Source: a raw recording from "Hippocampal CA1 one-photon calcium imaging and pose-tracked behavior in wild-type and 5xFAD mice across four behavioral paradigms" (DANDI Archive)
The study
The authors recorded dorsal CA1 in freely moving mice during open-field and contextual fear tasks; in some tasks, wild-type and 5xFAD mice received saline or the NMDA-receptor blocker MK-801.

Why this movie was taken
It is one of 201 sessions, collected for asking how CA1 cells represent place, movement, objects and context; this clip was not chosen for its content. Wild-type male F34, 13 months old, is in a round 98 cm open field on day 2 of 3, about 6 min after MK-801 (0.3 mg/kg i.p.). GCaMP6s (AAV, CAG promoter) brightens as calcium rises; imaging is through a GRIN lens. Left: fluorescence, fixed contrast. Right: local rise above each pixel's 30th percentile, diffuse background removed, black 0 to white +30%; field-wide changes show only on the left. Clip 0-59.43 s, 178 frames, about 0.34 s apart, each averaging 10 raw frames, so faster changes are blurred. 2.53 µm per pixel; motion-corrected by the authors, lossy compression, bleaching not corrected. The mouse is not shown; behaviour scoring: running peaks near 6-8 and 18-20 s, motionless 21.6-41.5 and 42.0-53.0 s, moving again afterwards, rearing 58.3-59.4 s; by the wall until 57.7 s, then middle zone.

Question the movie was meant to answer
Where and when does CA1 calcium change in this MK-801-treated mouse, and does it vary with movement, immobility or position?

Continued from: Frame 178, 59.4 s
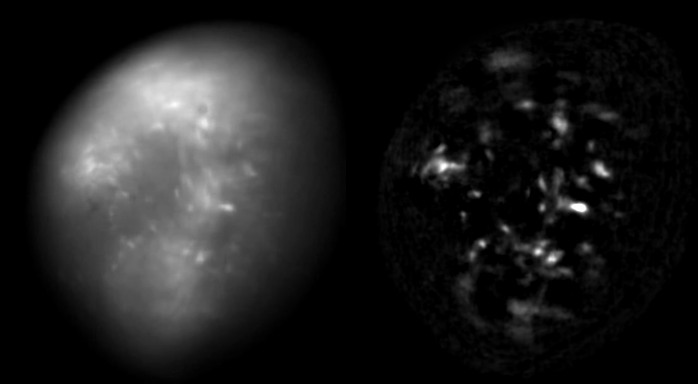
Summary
Dorsal CA1 appears as a sparse, rotating set of active cells on top of a slower field-wide signal. CA3 and entorhinal excitation, shaped by inhibition, can make a cell spike; calcium enters and GCaMP6s brightens, then fades over a second or more. At 0.0 s a couple of dozen compact sources and one broad, decaying source were active. Around the first running peak (6-8 s), neighbouring far-side cells were recruited in steps, and the leading group near the broad source neared saturation by 8.7 s. A chain beside the bright tissue lit at 18.8-19.5 s, during the second run. After the mouse stopped at 21.6 s, activity narrowed but continued: adjacent cells traded dominance beside the bright tissue, and central cells fired strongly at 38.9-40.3 s. New central cells joined at 53.4-55.7 s as movement resumed, then the fork's outer arm and a near-edge streak strengthened around departure from the wall and rearing. Meanwhile fluorescence between the cells rose about 16% into the first run and 7% into the second, sank during immobility and climbed about 22% from 50 to 58.4 s. Neuropil, out-of-focus cells or glia could carry this; recovery at the end shows it is not only bleaching, but blood flow or focus could add.

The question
Partly answered. Calcium does vary with movement, at two levels. The field-wide signal peaked during or just after each running peak and settled at its lowest in stillness, and new cell onsets were about four times as frequent around the first run and the final movement as in most of the immobility. At cell level, different sets were active during running (8.7 s), early stillness (22.8 s), late stillness (45.3 s) and after leaving the wall (59.4 s). The link is loose: the second run brought far less bright cellular activity than the first, a strong central burst came at 38.9-40.3 s without running, and the final rise began near 50 s, before scored movement. Neither running nor changing position is required for a cell to fire. With so few movement bouts, arousal, speed and place cannot be separated. Place dependence is unresolved: the mouse's path is not shown, and the outer arm was firing before it left the wall. Transients persist about 6 min after MK-801. In other mice, MK-801 at 0.2 mg/kg lowered CA1 fluorescence, raised cell-to-cell correlation and destabilised place maps [PMC11592077], but without saline or pre-drug data from this mouse its effect here cannot be judged. The field-wide signal also followed speed in two of three other MK-801 clips, clearly once slow trends are removed, and not in the one saline clip, which came from a different, 5xFAD mouse; that is too few to credit the drug.

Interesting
1. Two adjacent cells beside the bright tissue took turns as the brighter one during stillness: the upper at 24.5 s, the persistent cell at 28 s and again alone at 37.3 s, the upper at 42.3 and 51.7 s, with a third neighbour at 46.7 s. They also stayed bright together near 25-28 s, so independent firing is the simplest reading and competition through shared interneurons a guess. The exchanges are fairly certain, the mechanism is not. Demixed traces tested against time-shifted data, then interneuron silencing, would help.

2. The fork's outer arm at 59.4 s lies almost where an elongated source was active at 0.0 s, by the wall, with a similar outline, while the source about 10 µm away that fired during stillness looks different. If this is one cell, it is not exclusive to the middle zone. Identity is moderately likely. Cell footprints matched across the session, and firing maps from many passes, would test this.

3. The broad source, dominant at 0.0 s, lost half its local rise in about 5 s and was near baseline by 22.8 s, with smaller sources around its former position. That is slow for one GCaMP6s transient, so continued firing of overlapping deep neurons or slow glial calcium could produce it. Confidence in the decline is high, in its source low. Two-photon imaging with neuron- or astrocyte-specific sensors could separate them.

